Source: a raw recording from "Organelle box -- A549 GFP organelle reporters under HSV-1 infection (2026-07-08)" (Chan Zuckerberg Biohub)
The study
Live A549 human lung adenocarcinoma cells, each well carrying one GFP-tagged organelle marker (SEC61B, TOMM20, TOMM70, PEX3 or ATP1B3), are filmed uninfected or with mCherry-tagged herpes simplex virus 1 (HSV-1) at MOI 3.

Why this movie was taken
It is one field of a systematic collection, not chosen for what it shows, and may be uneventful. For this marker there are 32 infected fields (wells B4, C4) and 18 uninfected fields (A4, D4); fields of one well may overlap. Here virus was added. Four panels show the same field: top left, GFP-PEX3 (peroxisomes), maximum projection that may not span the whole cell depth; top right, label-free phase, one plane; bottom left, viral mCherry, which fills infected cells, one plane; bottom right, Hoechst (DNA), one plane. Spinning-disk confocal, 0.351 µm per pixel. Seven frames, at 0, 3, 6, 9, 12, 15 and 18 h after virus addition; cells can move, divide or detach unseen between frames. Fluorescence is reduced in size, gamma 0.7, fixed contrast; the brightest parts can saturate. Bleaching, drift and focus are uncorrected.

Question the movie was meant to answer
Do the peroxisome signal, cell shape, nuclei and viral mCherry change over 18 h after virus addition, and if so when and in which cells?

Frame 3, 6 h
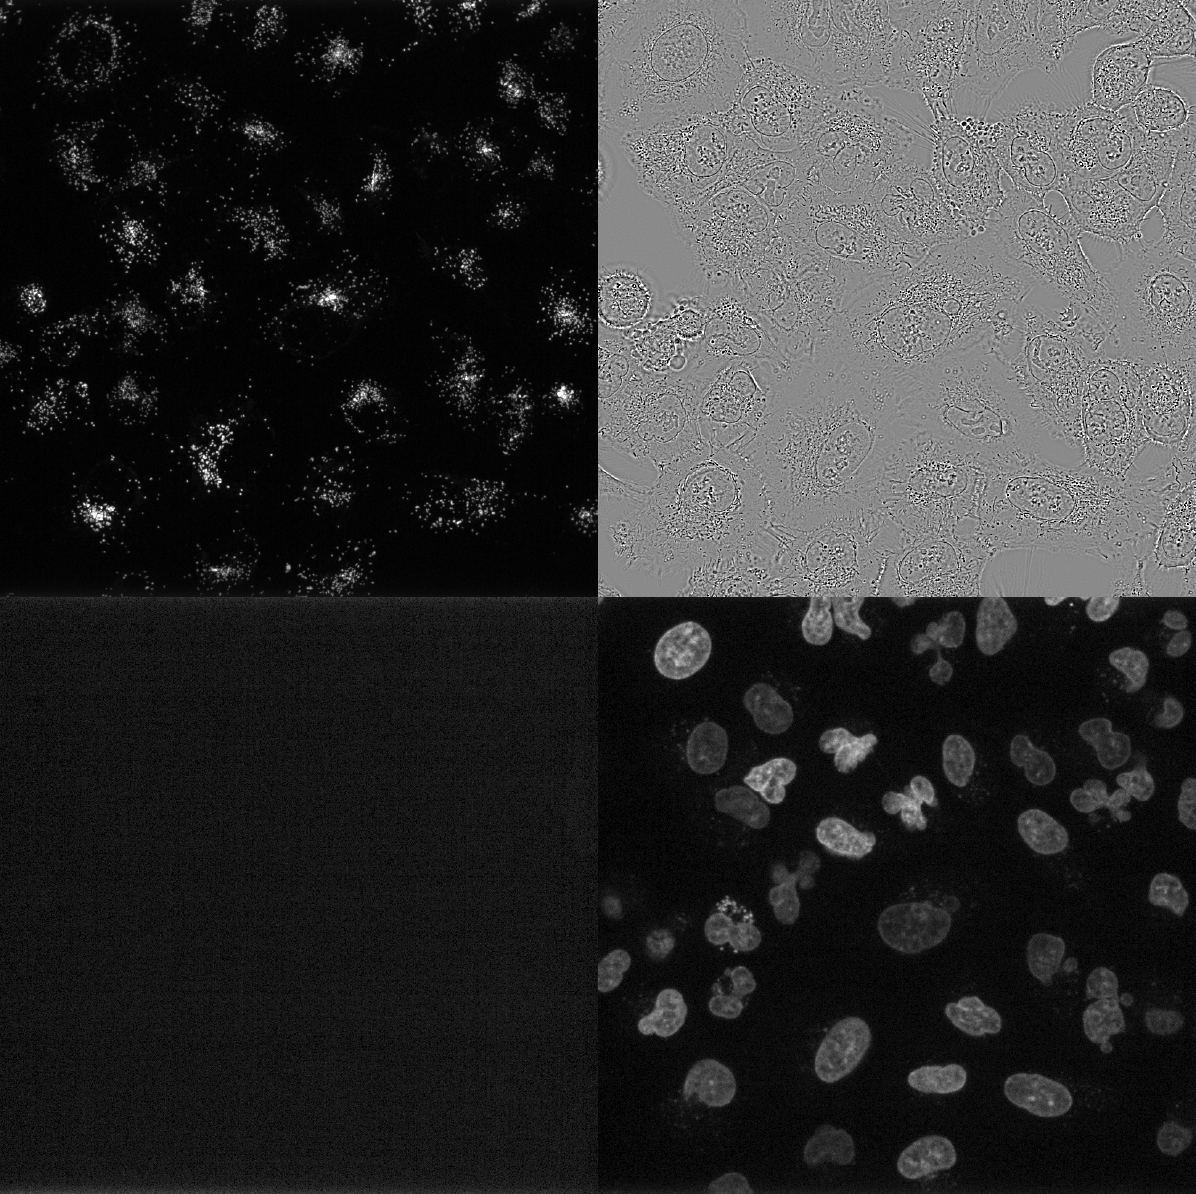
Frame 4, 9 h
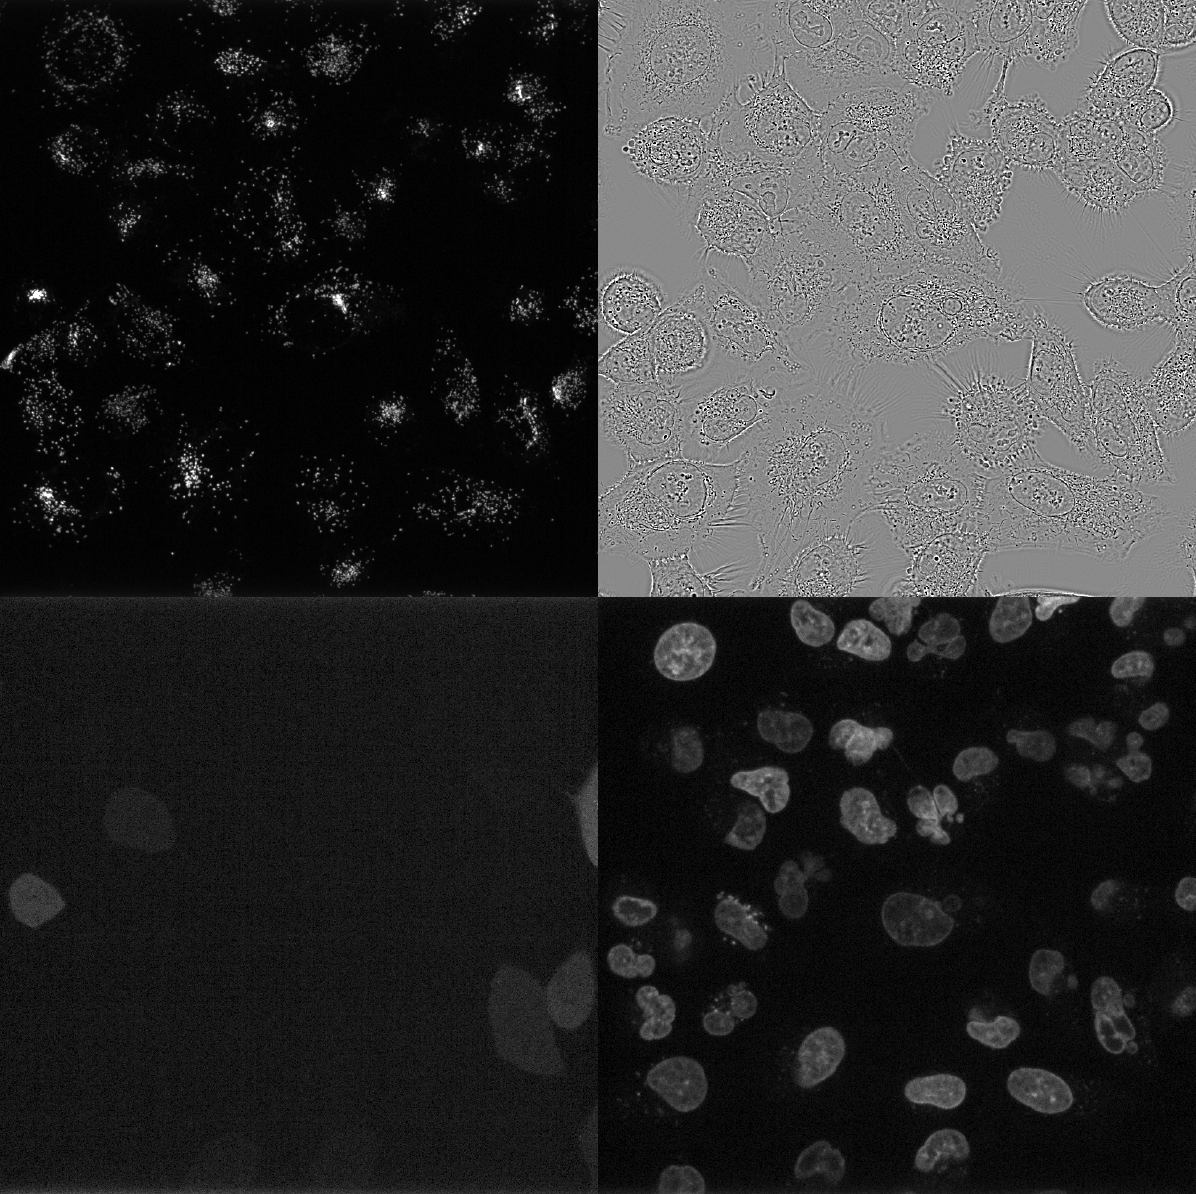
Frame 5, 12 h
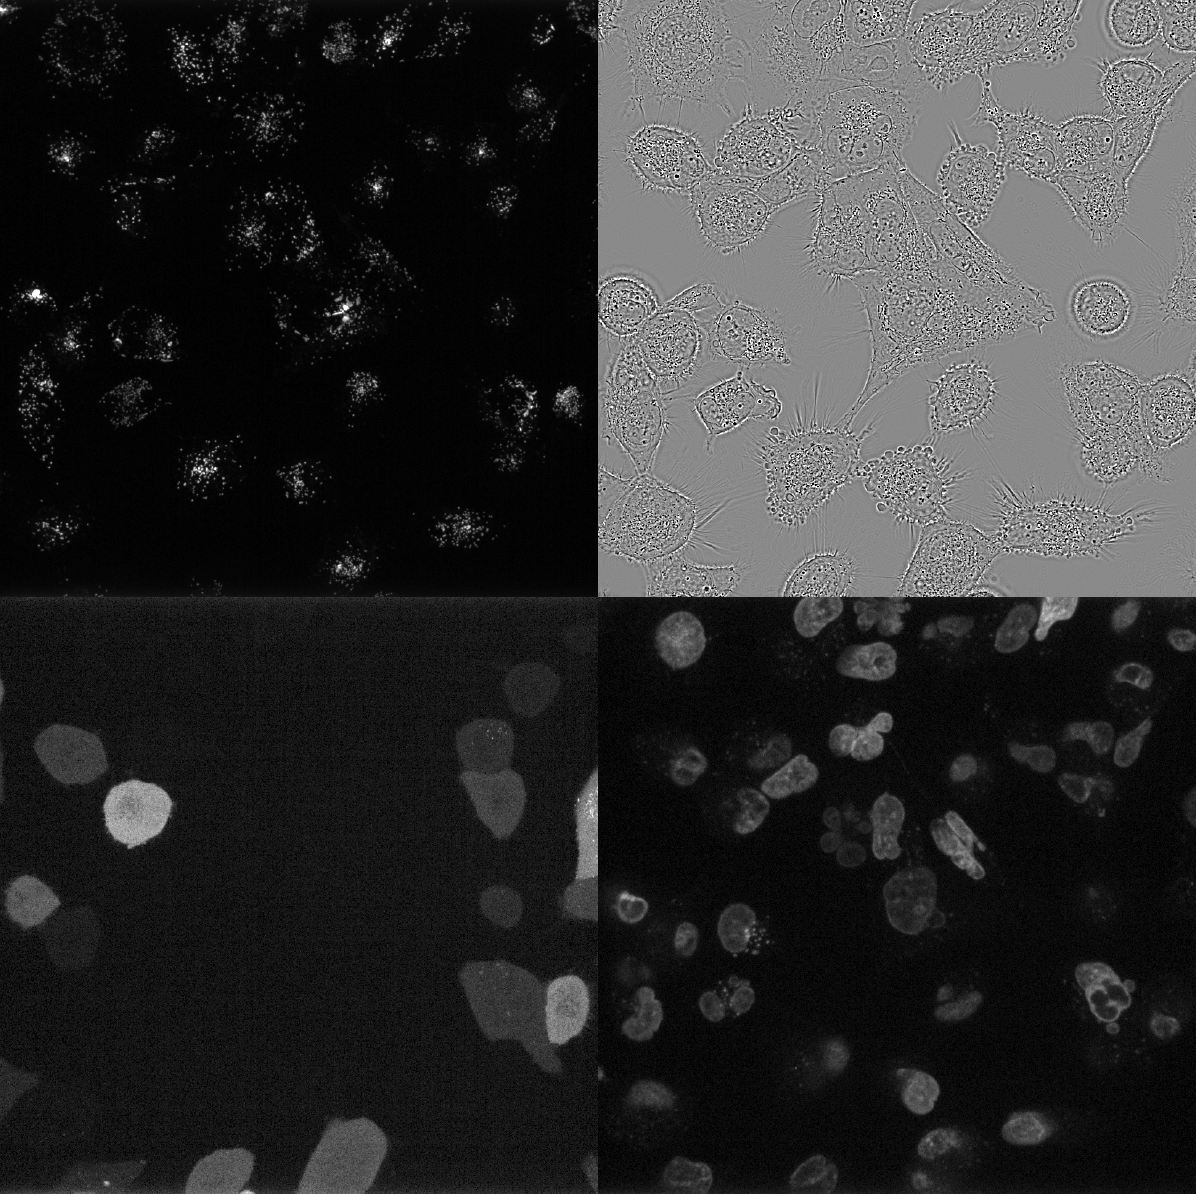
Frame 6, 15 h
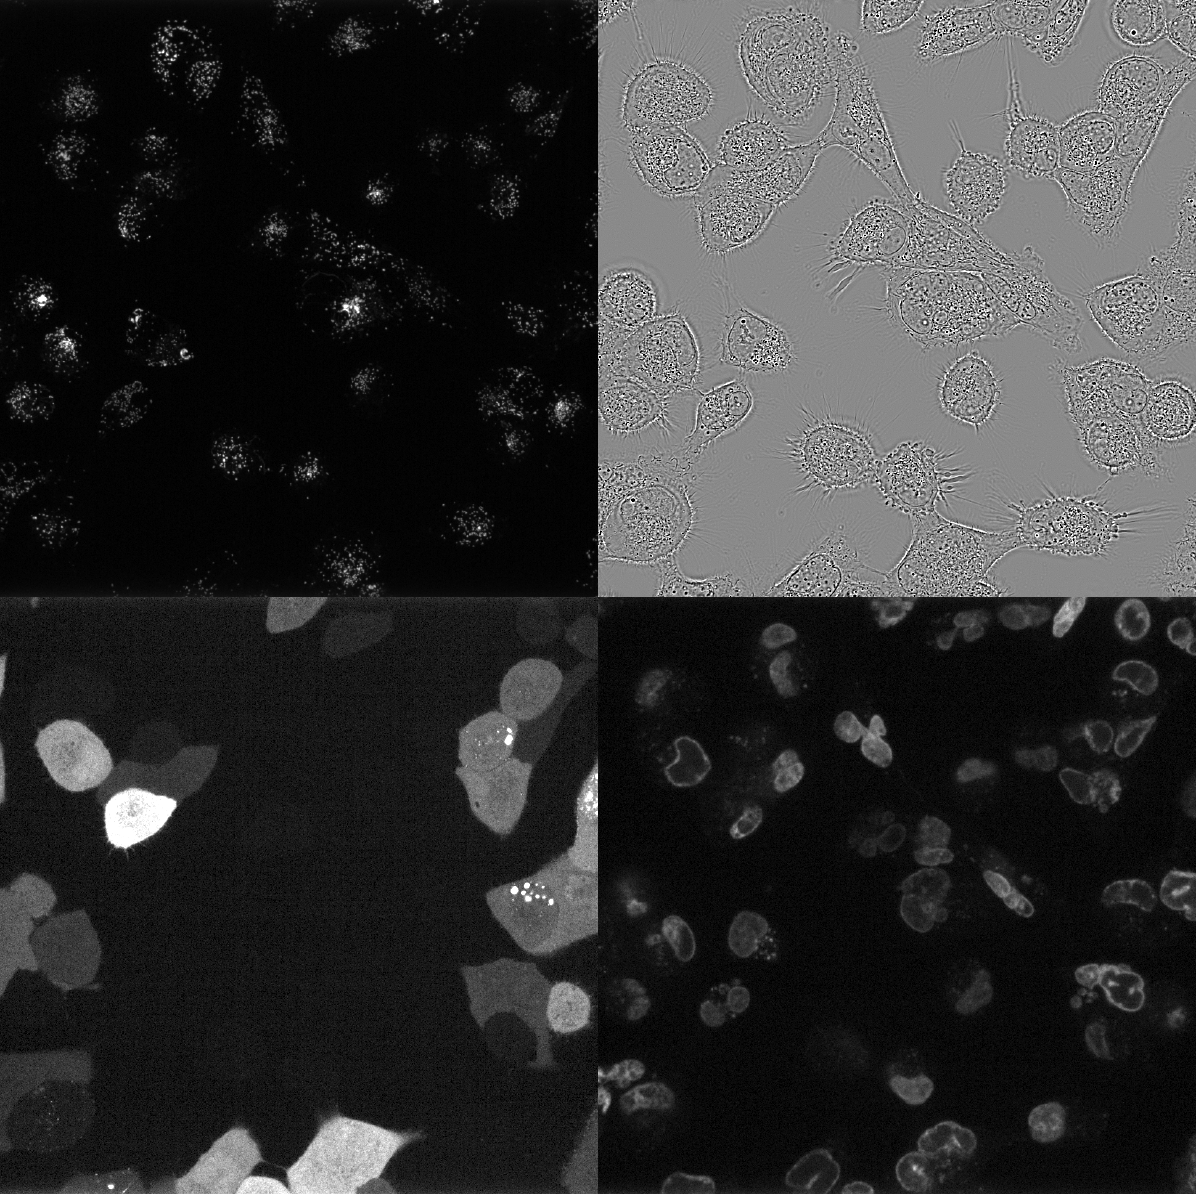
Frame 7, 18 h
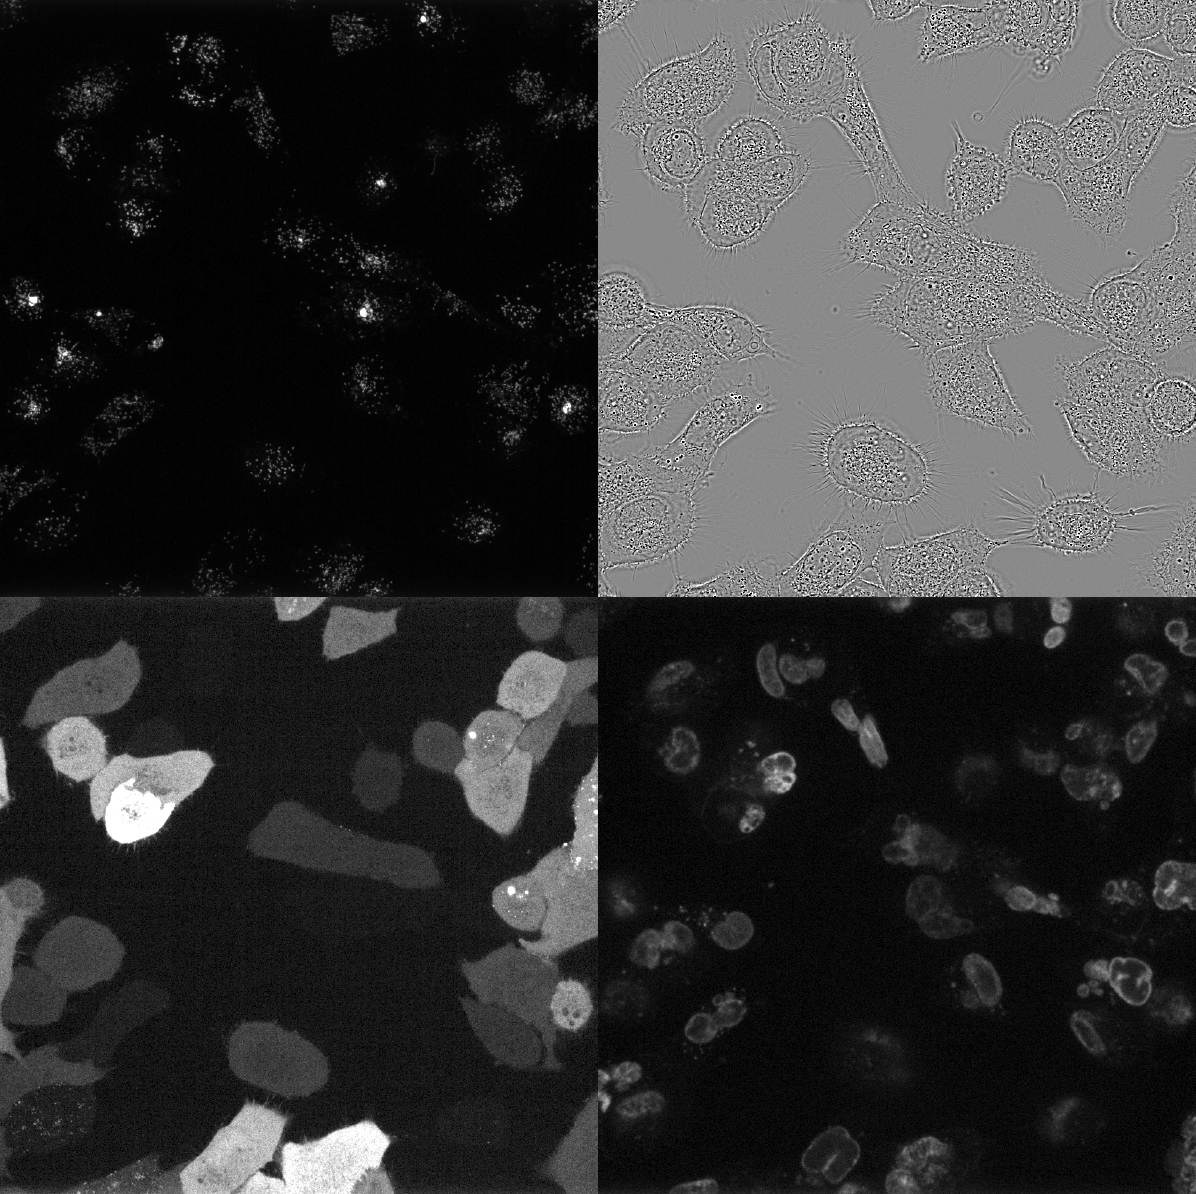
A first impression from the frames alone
PEX3-outlined rods and micrometre-scale rings in cells without clear reporter. PEX3 outlines rods or rings at 12 h and rings up to about 4 µm at 15 h, much larger than ordinary peroxisomes. Candidates are swollen peroxisomes, peroxisomes clustered around another organelle, or GFP-PEX3 redirected to ER, mitochondrial or lysosomal membrane, as PEX3 can be when overexpressed or when peroxisome import is impaired. Because clear viral reporter is absent, the change could be early or abortive infection, a bystander response, or a marker artefact.

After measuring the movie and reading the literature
Peroxisome-marker rings in one cell
In one virus-reporter-negative cell, a protein that normally marks tiny peroxisomes gathered into rings 2-3 micrometres wide, near clear bubbles at two of three time points; nothing shows that the virus caused it, and the "rods" also occur in uninfected wells.

PEX3 sits in the peroxisome membrane, and GFP-PEX3 in these cells normally appears as many small dots. The first reader saw rods and micrometre-scale rings in cells without clear viral reporter. Isolated DNA-free rings are there, but in 1 cell, in 1 of 6 movies. The decisive tests, a full-depth GFP stack, matrix and lysosome markers, and a count over many cells, could not be run, so membrane identity and cause are untested.

That cell has ordinary puncta from 0 to 9 h. At 12 h a bright bar lies on a GFP annulus matching a small phase circle; 0.24% of random in-cell positions match as well, in a post hoc test. At 15 h there are an open C-shaped ring about 2.8 µm across, hollow and without DNA, and a smaller ring. At 18 h a bright GFP body overlaps a clear vacuole of about 5 µm. Summed GFP held roughly to 15 h and then fell, while the share in the brightest pixels rose from 0.34 to 0.55. mCherry stays at background.

Several measurements speak against PEX3 coating a vacuole. Neither 15 h ring has a clear phase vacuole beneath it, the smaller one lies at the edge of the in-focus outline, and the 18 h GFP is filled around the inner circle, not a shell. Ring-continuity scores lie within the control range. Projection matters too: GFP is a maximum projection, reduced in size, while phase and mCherry are one plane. Puncta at different depths could merge into an apparent ring, and a vacuole could be missed.

The other examples are ordinary. The ring in the cell below encloses Hoechst signal, so it outlines a nuclear lobe or micronucleus, and that cell later turns reporter-positive. The central cell's arc follows its nucleus and its rods adjoin a nuclear bud in a cluster present from 0 h. Bright clumps are as common in uninfected movies, and one control has a bright-rimmed hole in a giant cell.

The best reading, at about 45%, is PEX3-bearing membrane or packed peroxisomes at vacuoles in one abnormal cell. Swollen peroxisomes, projected puncta and an autophagic body remain possible. Extranuclear Hoechst spots were present from the start, so the abnormality may predate any virus effect; a link to HSV-1 is not shown.

No paper accompanies the record. The nearest paper opened, PMC9366835, reports peroxisome enlargement by cytomegalovirus and increased numbers with HSV-1. What is left as new is a single-cell anecdote.

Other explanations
1) Swollen peroxisomes (about 15%). For: hollow ring, clear circle in phase. Against: nested vacuole at 18 h, the cell's other peroxisomes look normal; no matrix marker. 2) Separate puncta that look like a ring in projection (about 15% for the main cell; about 80% for the lower cell, around a nuclear lobe). For: maximum projection, reduced image, ring scores within control range. Against, for the main cell: no DNA inside, ring isolated, rim brighter than most of the cell's puncta. 3) Autophagic or lysosomal body in a stressed cell (about 15%). For: compact filled body at 18 h, summed GFP falling, cell retracting. Against: hollow at 15 h. 4) Chance gap among dots (about 10% for the main cell; the usual detector hit elsewhere). 5) HSV-1-driven early, abortive or bystander effect could underlie any of these: below 10%, not testable with one cell that stays reporter-negative.

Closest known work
Nearest paper opened: PMC9366835 (passages). HCMV enlarges and deforms peroxisomes late through ACBD5-ER contacts, ACBD5 overexpression enlarges them without infection, and for HSV-1 it says peroxisome numbers increase. Same: herpesvirus and peroxisome enlargement. Differs: HCMV, fibroblasts, 72-120 h. Left as new: only PEX3-marker rings near vacuoles in 1 reporter-negative A549 cell. PMC4172262 (passages opened): exogenous PEX3-GFP uses two import routes, one through the ER, and high expression may spill between them; no rings in the passages read. Abstracts only, not opened: PMC12238565 (high Pex3 in yeast gives peroxisome clusters surrounded by lipid droplets), PMC11811301 (peroxisomes recruited to Salmonella vacuoles), PMC4738463 (giant peroxisomes in a moss pex11 mutant).

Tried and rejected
Three automatic ring detectors mostly found chance gaps among dense puncta, with as many or more hits in controls; they detect the known rings but do not single them out, so their lack of an infected excess carries little weight. A first detector returned no output. In a 60-tile gallery with identities hidden (top 10 per movie, 12-18 h) the three clear tiles were all from the main movie at 15 h, one of them the DNA-filled lower-cell ring, but I had already seen them, so this was not blind; weaker picks came from infected and control movies. Bright-object counts showed no infected excess. The whole-cell GFP box is approximate and may include neighbours.

